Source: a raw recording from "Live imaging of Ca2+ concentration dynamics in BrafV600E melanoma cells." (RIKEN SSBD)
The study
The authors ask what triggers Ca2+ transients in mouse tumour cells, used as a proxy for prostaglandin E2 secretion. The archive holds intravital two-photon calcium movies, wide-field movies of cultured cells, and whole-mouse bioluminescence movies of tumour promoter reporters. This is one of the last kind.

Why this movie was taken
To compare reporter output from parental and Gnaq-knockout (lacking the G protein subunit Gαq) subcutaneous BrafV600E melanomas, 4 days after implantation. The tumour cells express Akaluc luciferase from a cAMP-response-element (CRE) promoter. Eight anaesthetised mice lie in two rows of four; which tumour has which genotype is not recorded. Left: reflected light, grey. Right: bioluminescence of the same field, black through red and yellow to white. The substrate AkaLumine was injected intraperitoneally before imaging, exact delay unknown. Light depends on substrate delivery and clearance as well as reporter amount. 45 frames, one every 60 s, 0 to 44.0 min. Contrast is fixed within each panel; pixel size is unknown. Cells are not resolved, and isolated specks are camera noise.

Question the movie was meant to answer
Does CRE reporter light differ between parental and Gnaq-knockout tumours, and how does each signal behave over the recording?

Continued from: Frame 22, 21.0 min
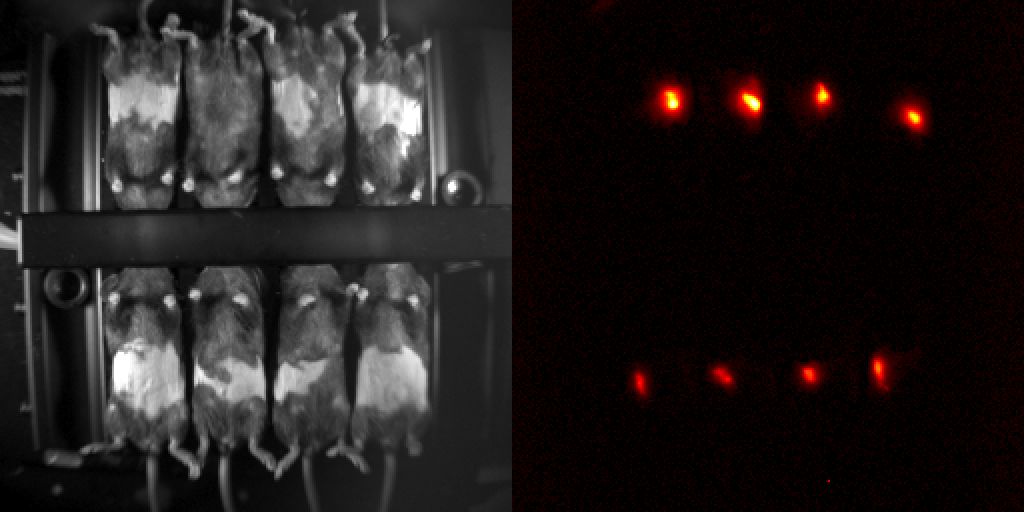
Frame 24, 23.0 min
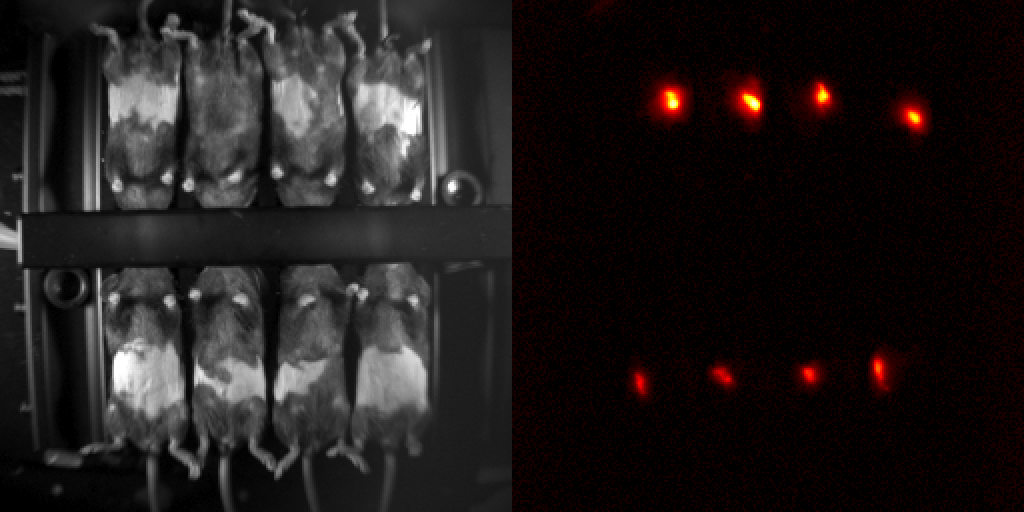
The tumours' light continues to decline, with AkaLumine loss probably still ahead of delivery. Over these two minutes the brighter row's second tumour and the opposite row's second and end tumours lose 8 to 10 per cent, and the first and far-end tumours of the brighter row lose about 3. The opposite row's third tumour falls by about a fifth, largely the reverse of its recent rebound. The brighter row's third tumour gains slightly and its total light now equals or passes the far-end tumour's, so it is no longer among the faint ones.

The shading over the second brighter-row mouse's back shifts slightly while its trunk and limbs stay put, probably because the chest and abdomen were caught at a different phase of breathing. Its tumour keeps falling at the pace of the previous minutes, so this small movement is not shaping the signal. Nothing here looks like a new CRE response, and the genotype comparison remains open.

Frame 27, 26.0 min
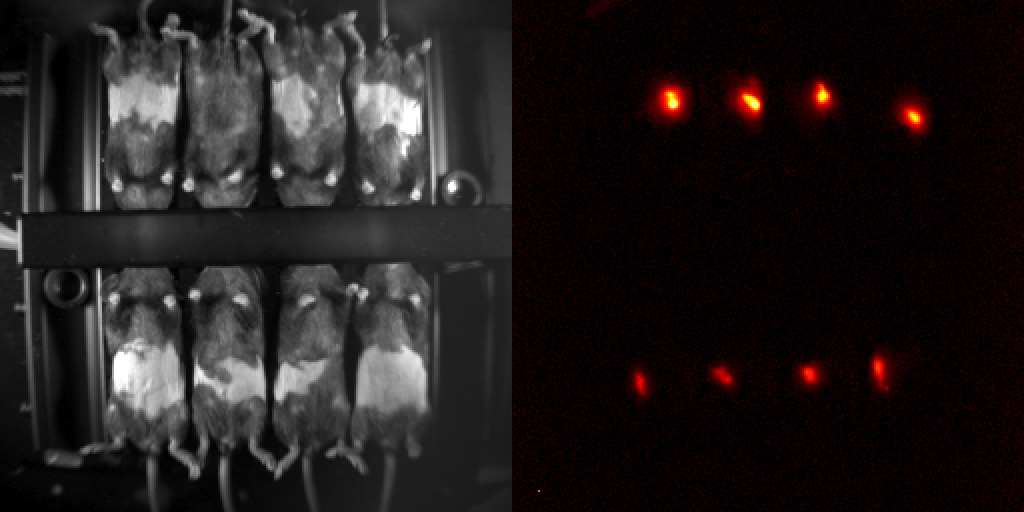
The tumours diverge further as AkaLumine is probably cleared from most of them. Over these three minutes the opposite row's second and end tumours lose about 15 per cent and its first, slow to fill and slow to turn, now declines by about 8. The brighter row's second tumour loses about 12 per cent, and its total light has fallen to that of the first tumour, which fades more slowly. The far-end tumour is nearly level. The opposite row's third tumour fluctuates upward again.

The brighter row's third tumour gains about 7 per cent more and now exceeds the far-end tumour in both core and total light. "Small and faint" therefore describes only its start. Slow substrate filling is the simplest cause: in another model, subcutaneous tumours on day 3 took about 26 minutes to reach peak light and about 10 minutes once vascularised (PMC2910476).

By now the recording is long enough for CRE-driven transcription and translation to begin adding some enzyme. The fall in most tumours could hide a small addition, so it does not measure cAMP signalling. Gαq's effect is still untested.

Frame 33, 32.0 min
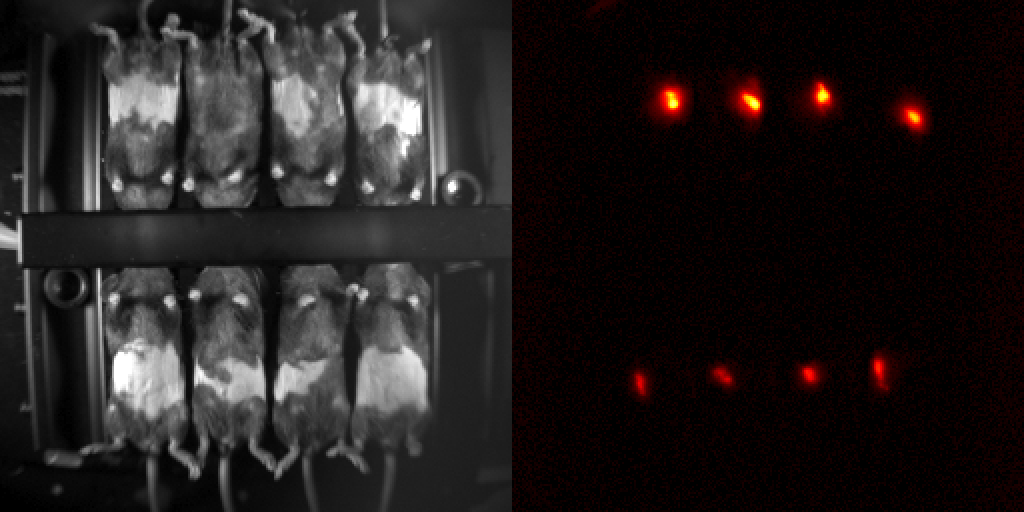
AkaLumine loss continues to outpace supply in both rows. Over these six minutes the opposite row's second, third and end tumours lose about a fifth of their light and its first about a tenth, while in the brighter row the first and second lose about an eighth and the far-end tumour just under a tenth. There is no common sudden step. Falling substrate is still the likeliest cause, with slower perfusion or cooling under anaesthesia as alternatives.

The brighter row's third tumour is the one exception. It gains until about 29 minutes, then levels off, ending about 7 per cent above its light six minutes ago and well above the far-end tumour. Its focus has become as broad as its neighbours', so the gain lies more in its surrounds than in its core. Late filling of poorly supplied parts fits this, and newly made Akaluc could also contribute.

The opposite row's end tumour looks longer because its main core fades faster than its tailward end. A genotype comparison would thus depend on the minute chosen. Each tumour's peak or summed light would be a fairer measure, but Gαq's effect still cannot be assigned.

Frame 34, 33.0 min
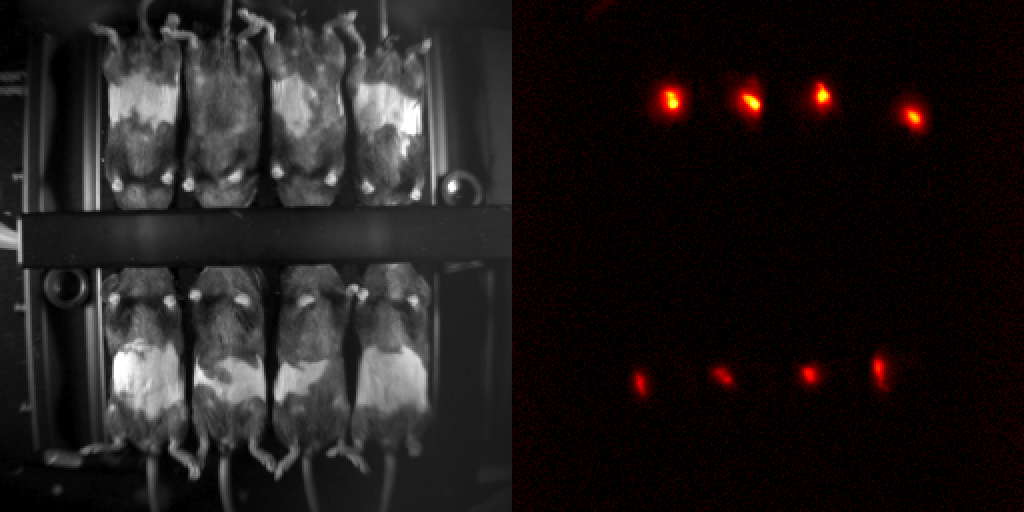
The tumours change by no more than a few per cent over this minute, as expected if AkaLumine is clearing slowly and not being cut off by a sudden failure of perfusion. The first and second tumours of the brighter row slip by 3 or 4 per cent, in line with their earlier slow decline, and the far-end tumour is level. In the opposite row, cores stay close to the level reached by 32 minutes, with any further loss no larger than frame-to-frame variation. All eight foci keep their place and shape.

The brighter row's third tumour keeps its late gain, apart from a dip of about 4 per cent, and still exceeds the far-end tumour. Its rise may therefore be over. Its cause, slow filling or newly made Akaluc, stays open. The animals' heads, limbs and trunks stay in place over this minute, and the Gαq comparison still awaits genotypes.

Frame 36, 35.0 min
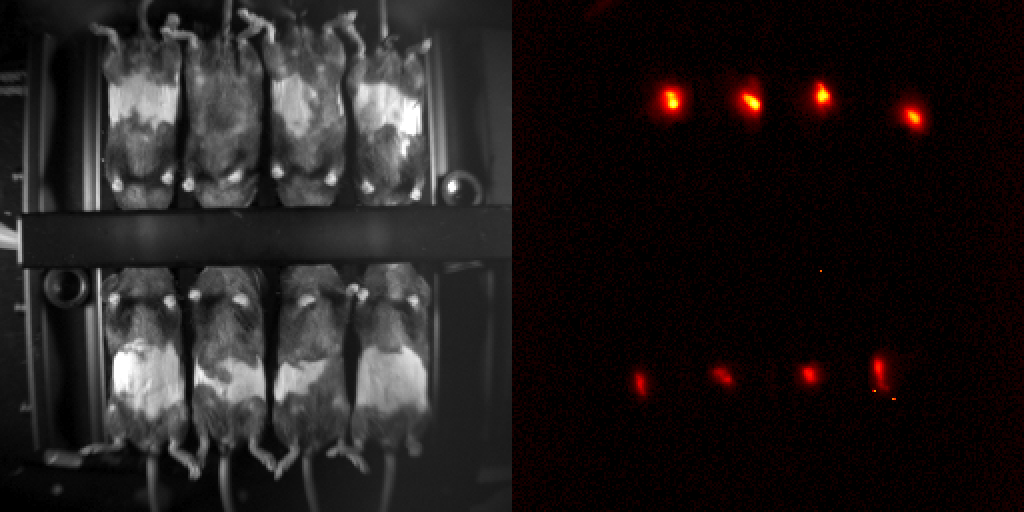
The tumours keep nearly steady output over these two minutes, so AkaLumine supply, its loss and existing Akaluc activity probably remain close to balance. All eight foci hold their place and shape. In the opposite row, cores stay at their lowered level; any further weakening is within frame-to-frame variation, so the sag seen by 32 minutes persists without clearly accelerating. In the brighter row, the third tumour keeps its late gain, which argues against a brief fluctuation but still does not separate slow substrate filling from newly made enzyme.

The pinpoint flashes beside the opposite row's end tumour appear in a single frame, as does one away from any tumour. They are camera noise, not new tumour deposits or a burst of CRE activity, since tissue would blur light from real cells and luciferase could not appear so abruptly. Excluding them matters if that tumour's light is summed. Gαq's effect remains untested.

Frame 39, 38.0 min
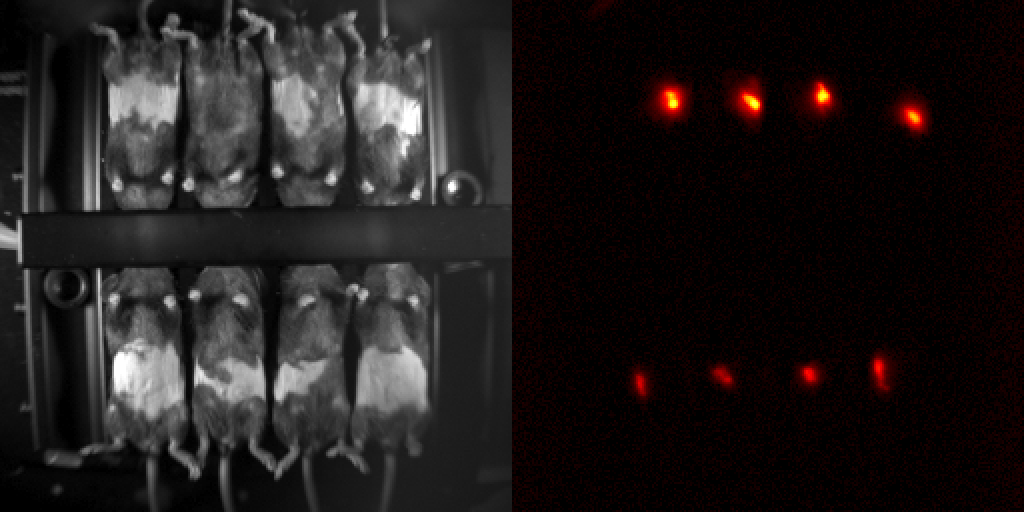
The tumours lose light again over these three minutes, so AkaLumine loss probably still exceeds supply. The opposite row's second, third and end tumours fall by about a tenth and its first by about 4 per cent; in the brighter row the first and second fall by 7 or 8 per cent and the far-end tumour by about 5. The loss is gradual and shared. A collapse in perfusion or oxygen would probably have dimmed one tumour abruptly, and none does.

The brighter row's third tumour still exceeds the far-end one, but it has gained nothing since 35 minutes and may be about 3 per cent lower. Its late rise has therefore ended, as expected if slow substrate filling has finished and clearance is catching up. New Akaluc synthesis offset by falling substrate would look the same, so this does not settle the cause.

The pinpoint flashes near the opposite row's end tumour have not returned, supporting their reading as noise. Gαq's effect remains unassigned.

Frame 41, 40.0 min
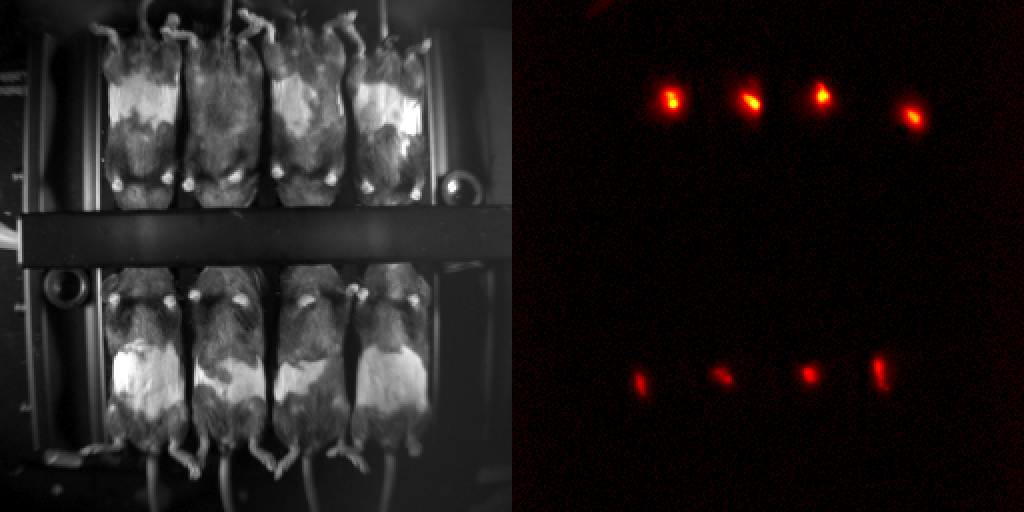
The tumours change only slightly over these two minutes, with AkaLumine probably still clearing slowly. The brighter row's first three tumours are each down by 3 or 4 per cent and the far-end tumour is level. In the opposite row the first and second lose about 6 per cent while the other two are up by a similar or smaller amount, within their frame-to-frame variation. The brighter row's third tumour now declines alongside its neighbours. Its core is close in intensity to those of the first two, mostly because those have faded, and its focus is now about as broad as theirs.

The contrast between rows has outlasted the early filling by more than half an hour, so a short injection delay alone is unlikely to explain it. More active Akaluc, larger or shallower tumours, or better substrate exposure in the brighter row could. Even if each row proved to be one genotype, handling differences between rows would be confounded with loss of Gαq.

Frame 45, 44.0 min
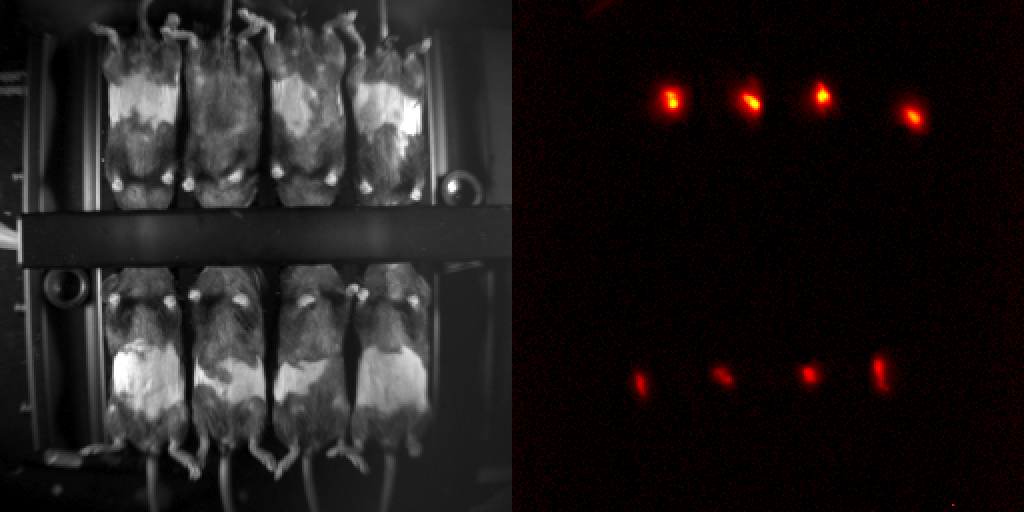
The tumours end the recording still fading slowly, so AkaLumine loss probably exceeds supply in all of them. Over these four minutes every tumour loses some light, about 4 per cent in the brighter row's third and 6 to 10 per cent in the others. No tumour shows the rapid fade expected if substrate ran out or perfusion failed.

Across the movie, the early rise within minutes fits substrate filling. Most tumours peaked between 8 and 14 minutes and then declined, ending at about a quarter to three fifths of their maximum. The brighter row's third tumour peaked only near 29 minutes and has lost little since. A staggered rise and fall from substrate delivery and clearance accounts for this without any change in CRE activity.

Every tumour has CRE-reporter activity, and the brighter row still outshines the other, by about sixfold in total light. If the genotype key shows that both rows contain Gαq-deficient tumours, their persistent light would mean Gαq is not essential for CRE output. Whether its loss lowers that output needs the key, plus correction for tumour cell number and substrate exposure.

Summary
BrafV600E tumour cells accumulate Akaluc over hours when cAMP signalling, classically through PKA and CREB, drives the CRE promoter. Light then requires AkaLumine from the blood, plus ATP and oxygen. All eight tumours already glowed at 0 min. Over the first minute they brightened in place, roughly three- to sixfold in one row and two- to threefold in the other, too fast for new transcription and best explained by substrate filling.

The rise slowed but continued, and there was no lasting plateau. Seven tumours peaked between 8 and 14 min and then declined, gradually overall, to about 25–60% of their maximum by 44 min; the third in the opposite row also jumped up and down. The first and second tumours of the brighter row were clipped by the display from about 3–4 min to about 18–22 min, so their peaks and falls are underestimated. Falling substrate is the likeliest cause; cooling, reduced perfusion or anaesthetic could contribute. The brighter row's third tumour instead gained until about 29 min, passing the far-end one near 23 min, then lost only about 15%.

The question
The movie answers this partly. It shows how each signal behaves: a fast rise, a staggered peak and a slow decline. It also shows one row brighter throughout. Compared at each tumour's own peak, the rows do not overlap, and the brighter row averages at least fourfold more light; total light differs about fourfold at 7 min and sixfold at 44 min. In a companion recording from the same day, with Ptgs1/2-knockout tumours, the same row is also brighter, which could reflect genotype layout or row handling.

It does not show whether Gαq loss lowers CRE light, because genotypes are unassigned and could follow rows or be mixed. Even with the key, tumour cell number, depth, fur and substrate exposure would need correction. Light reflects accumulated enzyme and cannot exclude brief Ca2+ or PGE2 responses.

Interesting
1. The brighter row's third tumour nearly doubles its light from 7 to 29 min while most others weaken, mainly because its focus broadens around a nearly constant core. Late filling of poorly perfused parts is likely: in another model, day-3 subcutaneous tumours peaked at about 26 min and vascularised ones at about 10 (PMC2910476). Companion recordings also contain late-rising tumours. New Akaluc synthesis is possible. I am confident of the gain, not its cause. A co-expressed constitutive luciferase with a separate substrate, plus perfusion imaging, would help separate them.

2. Light is lost unevenly within some tumours: the brighter row's first core becomes two-lobed by 18 min as its main core fades faster than a tailward lobe, and the opposite row's end focus looks longer by 32 min for the same reason. Regions may differ in perfusion, oxygen or enzyme. Confidence is moderate. Sectioning for Akaluc, vessels and hypoxia would test it.

3. Faint body glow near the brighter row's third tumour is greatest at about 8–12 min and weaker by 32 min, although that tumour brightened, so scatter from it is not the whole source. Two alternatives remain: light from the brighter neighbouring mouse reflected off the facing flank, as seen between adjacent mice elsewhere (PMC10533401), and weak AkaLumine luminescence in normal tissue such as liver (PMC7660630). Confidence is low, near noise. Imaging this mouse alone, and tumour-free mice given AkaLumine, would separate them.

